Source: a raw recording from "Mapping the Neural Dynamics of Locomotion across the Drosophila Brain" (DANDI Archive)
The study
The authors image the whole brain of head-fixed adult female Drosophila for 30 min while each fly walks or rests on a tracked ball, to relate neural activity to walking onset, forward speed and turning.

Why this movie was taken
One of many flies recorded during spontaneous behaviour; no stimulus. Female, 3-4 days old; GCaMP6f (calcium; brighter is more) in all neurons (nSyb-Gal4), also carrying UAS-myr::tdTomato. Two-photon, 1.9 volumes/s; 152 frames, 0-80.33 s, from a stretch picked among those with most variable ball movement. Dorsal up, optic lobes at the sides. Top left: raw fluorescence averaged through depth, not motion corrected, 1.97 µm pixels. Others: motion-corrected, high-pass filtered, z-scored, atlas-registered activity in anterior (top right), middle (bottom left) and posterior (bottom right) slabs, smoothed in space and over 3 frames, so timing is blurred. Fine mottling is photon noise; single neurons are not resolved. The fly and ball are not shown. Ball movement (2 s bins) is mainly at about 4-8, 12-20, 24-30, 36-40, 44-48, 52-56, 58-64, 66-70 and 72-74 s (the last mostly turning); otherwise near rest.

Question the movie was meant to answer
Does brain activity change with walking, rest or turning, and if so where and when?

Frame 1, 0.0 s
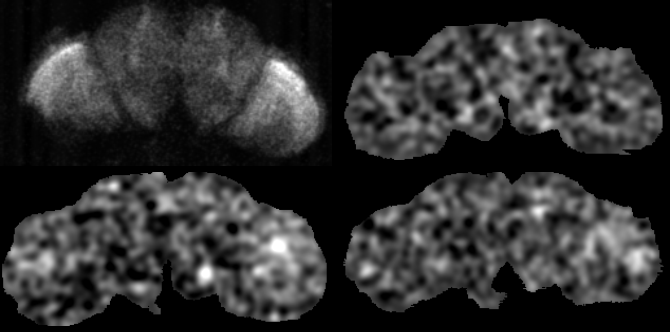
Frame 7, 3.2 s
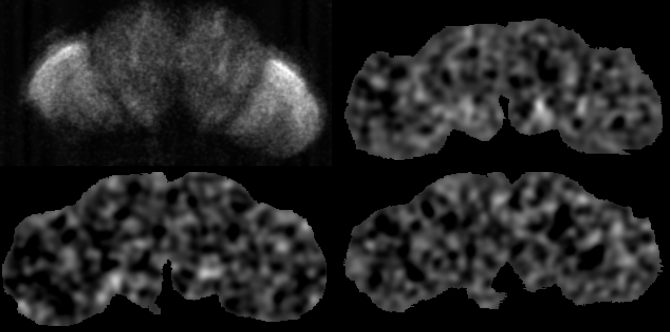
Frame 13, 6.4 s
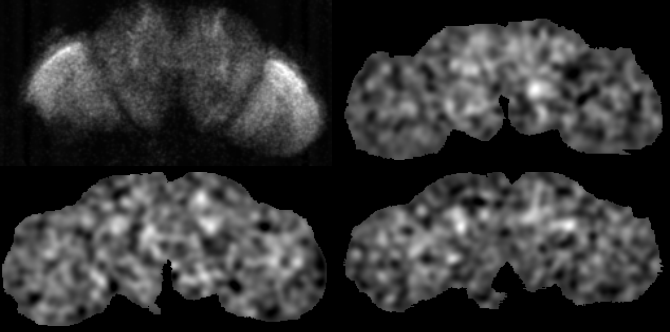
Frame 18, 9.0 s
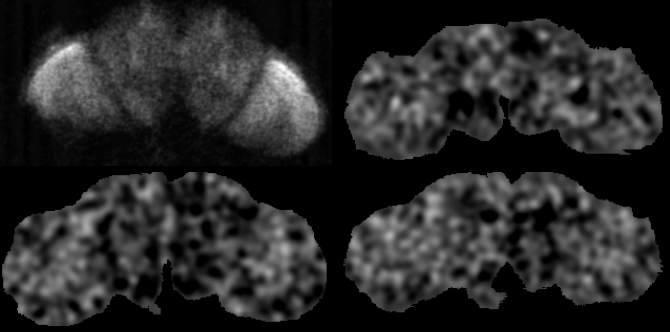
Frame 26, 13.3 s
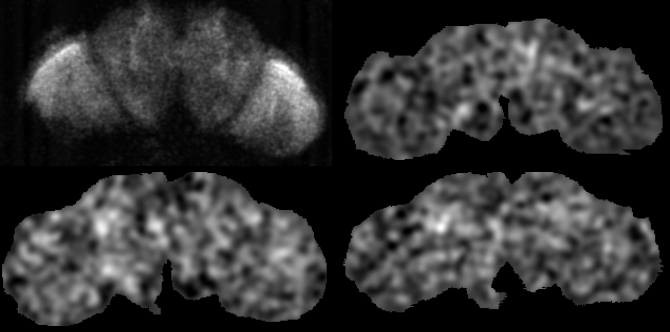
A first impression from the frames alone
One optic-lobe spot lights up repeatedly as movement bouts end. Seen: a compact focus at nearly the same place in this lobe stands out at 0.0 s (general decline), 20.2 s (after bout 2), 29.8 s (end of bout 3), weakly at 47.9 s (end of bout 5) and 63.8 s (late in bout 7). The dorsal centre is falling or low at most of these times, and the opposite lobe shows no equally compact partner. Known: optic-lobe neurons respond to self-generated visual motion and are modulated by walking. Inference: recurrence at one site near bout ends suggests a defined neuropil, perhaps lobula or inner medulla, with a stopping-related or slowly decaying response, rather than a lobe-wide gain change. Position was matched by eye, so the coincidence needs testing.

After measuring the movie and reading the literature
Optic-lobe spot tracks walking, not stopping
A small area in the fly's optic lobe does light up repeatedly, but it rises in all nine bouts of movement and has a weaker partner on the other side, so it looks like a strong, slightly delayed version of the known brain-wide walking signal rather than a stop signal.

First, what could not be tested: the full 30 min of bout ends, darkness, tdTomato, signed turning, axial motion and atlas labels. The clip is 152 of 3384 volumes, chosen for variable movement, with behaviour in 2 s bins. So a weak stopping response cannot be excluded.

The spot is real. A compact dorsal, mid-lobe site in the middle slab is bright at nearly the same place in frames 1, 57 and 121. Two of the five cited moments, frames 39 and 91, do not stand out from their surroundings. Chosen in one half of the clip and measured in the other, its gain on the brain mean is at the 99th percentile.

Stopping is not its main driver. It rises in 9 of 9 bouts and averages 140 moving against 50 resting. Walking explains 68% of its variance, offset alone 10%. The other lobe has a weaker, broader partner, r=0.79.

The first reader's timing has a real basis. The site peaks after the brain mean in 8 of 9 bouts, usually by half a second but in two by 2.6-2.7 s. With the simultaneous brain mean removed it is high around bout ends (+0.73 SD); allowing short delays leaves +0.21 SD, p=0.10. A late version of the walking signal covers most of this, not surely all.

Across six flies, walking beats offset-only and onset-only regressors in 12 of 12 lobes; held-out high gain appears in 9 of 12 lobes, both sides in 3 of 6 flies. An added offset term is significant in 2 of 12 lobes, both left and neither in this fly; the residual test finds 0 of 5 other right lobes. That test has weak power, recovering an injected bump in 5 of 12 lobes.

Could processing produce it? Smoothing and slab averaging blur time and depth and make any compact blob partly a display product; 12.7% of site pixels are clipped to black. Yet raw, unregistered right-lobe fluorescence follows the site, r=0.85, and in-plane shift hardly does.

The nearest paper opened, Aimon 2023, reports that all regions rise with walking, follow walking rather than its start or end, and persist with eyes covered. The source abstract reports locomotor signals in about 40% of the brain; the paper was unavailable. Left as new is only the focal position and this fly's right-side delay. Cause, cell type and visual or motor origin are untested. I put a delayed walking signal at about 80% and score the finding low.

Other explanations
1. A true stopping response at this site: about 7%. For: offset residual and 8 of 9 late peaks in this fly, offset term in 2 of 12 lobes. Against: rise in 9 of 9 bouts, offset-only R2 0.10 against walking 0.68, right lobe 0 of 5 other flies.
2. Integration of walking or turning within a bout, or slow decay, rather than a fixed delay: a variant of the main explanation, about 30% within it; would suit the two peaks delayed 2.6-2.7 s. Not tested.
3. Visual response to self-motion or the ball, as upstream drive: about 30%, compatible with the main explanation. For: location and left/right divergence in fly_101 (r=0.34). Published painted-eye and norpA flies keep the global signal, which does not test this focus. Central left-right difference as a rough turn proxy: 1 of 18 tests p<0.05 (the main fly, mid-slab ventral pair, r=0.31, p=0.03).
4. Movement, registration or projection artefact: about 8%. Against: weak relation to raw shift and same-sign change over the whole lobe. Axial motion and tdTomato unchecked.
5. Noise coincidence: under 2%. Against: location stable within 13 px between clip halves and held-out gain at the 99th percentile.

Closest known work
PMC10168698 (Aimon 2023; opened), nearest: pan-neuronal GCaMP in walking flies; all brain regions positively correlated with walking, primarily with walk and not its start or end; calcium slower than walking; nsyb optic-lobe components ('mostly medulla and lobulla') listed; similar with painted eyes. Differs: light-field imaging, and no focal optic-lobe site in the passages read. Left as new: only the focal position and this fly's right-side delay.
PMC6395010 (Aimon 2019; opened): global rise in walking, also in norpA flies; optic-lobe components described mainly for light.
PMC9651947 (Turner 2022; opened): walking suppresses evoked responses of small-object optic glomeruli; notes locomotor signals in the visual system, citing the source preprint. Differs: evoked responses, opposite sign.
PMC10495430 (Schaffer 2023; opened): most neurons of the dorsal central brain correlate with running; cites locomotion-elicited optic-lobe activity. Differs: imaged volume is dorsal central brain.
PMC3810598 (not opened; opening seen): locomotor activity and octopamine alter motion-sensitive visual neurons.

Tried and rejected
Post-offset level against 400 random lobe ROIs: 48th percentile in the main movie. Residual after brain mean, lag terms, circular-shift null and injected control. Walking, offset and onset regressors with split-half site choice. Raw shift and brightness. Bout-by-bout location of the right-lobe maximum: within about 14 px of (282,77) in 7 of 9 bouts; exceptions 52-57 and 72-75 s. Left-right difference against central pairs: 1 of 18 tests p<0.05. View of fly_101: foci on both sides at different times. Searches on walking offset and optic-lobe walking activity gave no closer match. Corrected from my first draft: I had called the 7.4 s peak mid-bout; it falls in the bout's last bin.

